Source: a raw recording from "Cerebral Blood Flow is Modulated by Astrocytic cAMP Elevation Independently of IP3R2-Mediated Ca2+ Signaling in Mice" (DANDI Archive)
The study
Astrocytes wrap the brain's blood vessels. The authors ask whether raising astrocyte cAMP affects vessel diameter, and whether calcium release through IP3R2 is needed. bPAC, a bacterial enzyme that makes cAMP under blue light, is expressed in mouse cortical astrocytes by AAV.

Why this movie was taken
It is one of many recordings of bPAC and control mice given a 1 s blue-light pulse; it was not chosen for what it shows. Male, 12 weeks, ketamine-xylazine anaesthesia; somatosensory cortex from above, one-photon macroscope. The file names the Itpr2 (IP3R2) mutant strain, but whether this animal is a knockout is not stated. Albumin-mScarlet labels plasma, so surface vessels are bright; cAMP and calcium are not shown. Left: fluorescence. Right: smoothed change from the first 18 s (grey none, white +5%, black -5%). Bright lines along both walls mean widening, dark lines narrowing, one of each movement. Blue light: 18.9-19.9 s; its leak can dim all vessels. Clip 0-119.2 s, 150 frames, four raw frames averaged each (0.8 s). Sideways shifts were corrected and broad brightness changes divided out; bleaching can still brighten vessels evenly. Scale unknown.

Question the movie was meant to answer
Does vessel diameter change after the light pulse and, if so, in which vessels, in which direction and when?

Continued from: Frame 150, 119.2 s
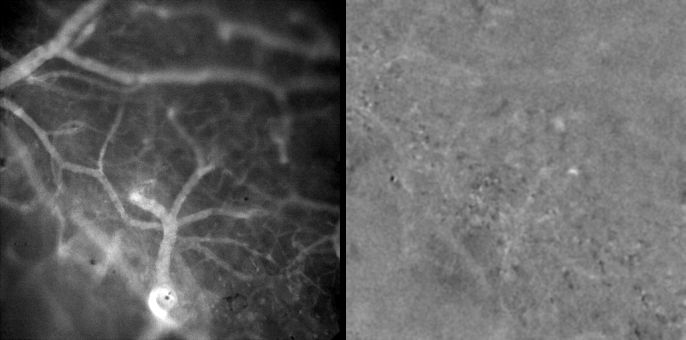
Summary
Smooth muscle tone sets the calibre of cortical surface arteries, while veins stretch mostly passively. Astrocyte endfeet wrap the vessels within the tissue, so astrocyte cAMP could relax arterial muscle through a released signal. Before the light, the presumed arteries were 3 to 8% narrow at 0 and 16.0 s, recovered within about 1.6 s each time, and overshot by 2 to 4% near 3 s, showing spontaneous changes in tone or pressure. During the pulse only leak was clear, and the arteries were 1 to 3% narrow at 20.0 s. The large trunk, its long branch and the thinner tree began to widen by 22.4 s and were clearly dilated, by about 7 to 12%, from 25.6 to 37.6 s. Short narrowings near 39, 44-46 and 58-61 s interrupted this, then repeated falls every few seconds with shrinking rebounds to about 83 s. The thinner tree's ascending branch widened later and slowly outlasted the dips, and the presumed veins joined faintly from about 24 to 30 s. A rebound at 89.6-92.0 s came last; the large artery then stayed near rest until 119.2 s.

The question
Vessel diameter does change after the pulse. Presumed arteries widen, starting 2 to 3.5 s after light onset (paired bright wall lines at 22.4 s, strong by 25.6 s). The widening lasts to about 80-90 s with interruptions (44.0 s shows one), and is nearly absent in the large artery at 88.0 and 119.2 s. Presumed veins widen less, later and partly one-sidedly, about 8% at most in a tributary and 3 to 5% in the trunk. No sustained narrowing follows; brief late constrictions, about 4% in the long branch at 93.6 s, are smaller than those before the light. The movie answers direction and timing clearly, but vessel type only indirectly: the fast constrictions run through the trunk, long branch and thinner tree and stop at the junction with the presumed veins. Two control recordings show no comparable sustained arterial widening, and another recording of this animal does widen, which favours a role for bPAC. Still, strong blue light alone dilates surface arterioles but not veins in mice without light-sensitive proteins (PMC5290324), so single trials cannot prove that astrocyte cAMP was the cause, nor test IP3R2.

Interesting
First, brief narrowings occur before the light and also interrupt the dilation. They strike the arteries together while the presumed veins stay flat, so focus or whole-field movement explains them poorly. Contractile events may persist on top of relaxed muscle, although arterial pressure could contribute. I am confident they recur, but unsure why. Recording arterial pressure, breathing and smooth muscle calcium would separate these causes.

Second, the ascending branch stays wide at 44.0 s while the large artery nearly returns to rest. Only its lower end follows the fast arterial swings; the rest widens from about 26 to 28 s, peaks near 58 s and has not fully recovered at 119.2 s. It may contain less contractile muscle or receive a local dilator, or its upper part may be a vein. I am confident of the difference, not its cause. Labelling smooth muscle actin, tracing flow direction and repeating trials would test this.

Third, the fine curved vessel beyond the presumed veins turns bright between 75.2 and 76.8 s and loses this between 112.8 and 116.0 s, without matching changes in its neighbours. A temporary local change in red cell content is a guess; fine vessels also flicker in a control recording, so it need not depend on bPAC. Two-photon line scans of red cell flux, with depth stacks, would test it.

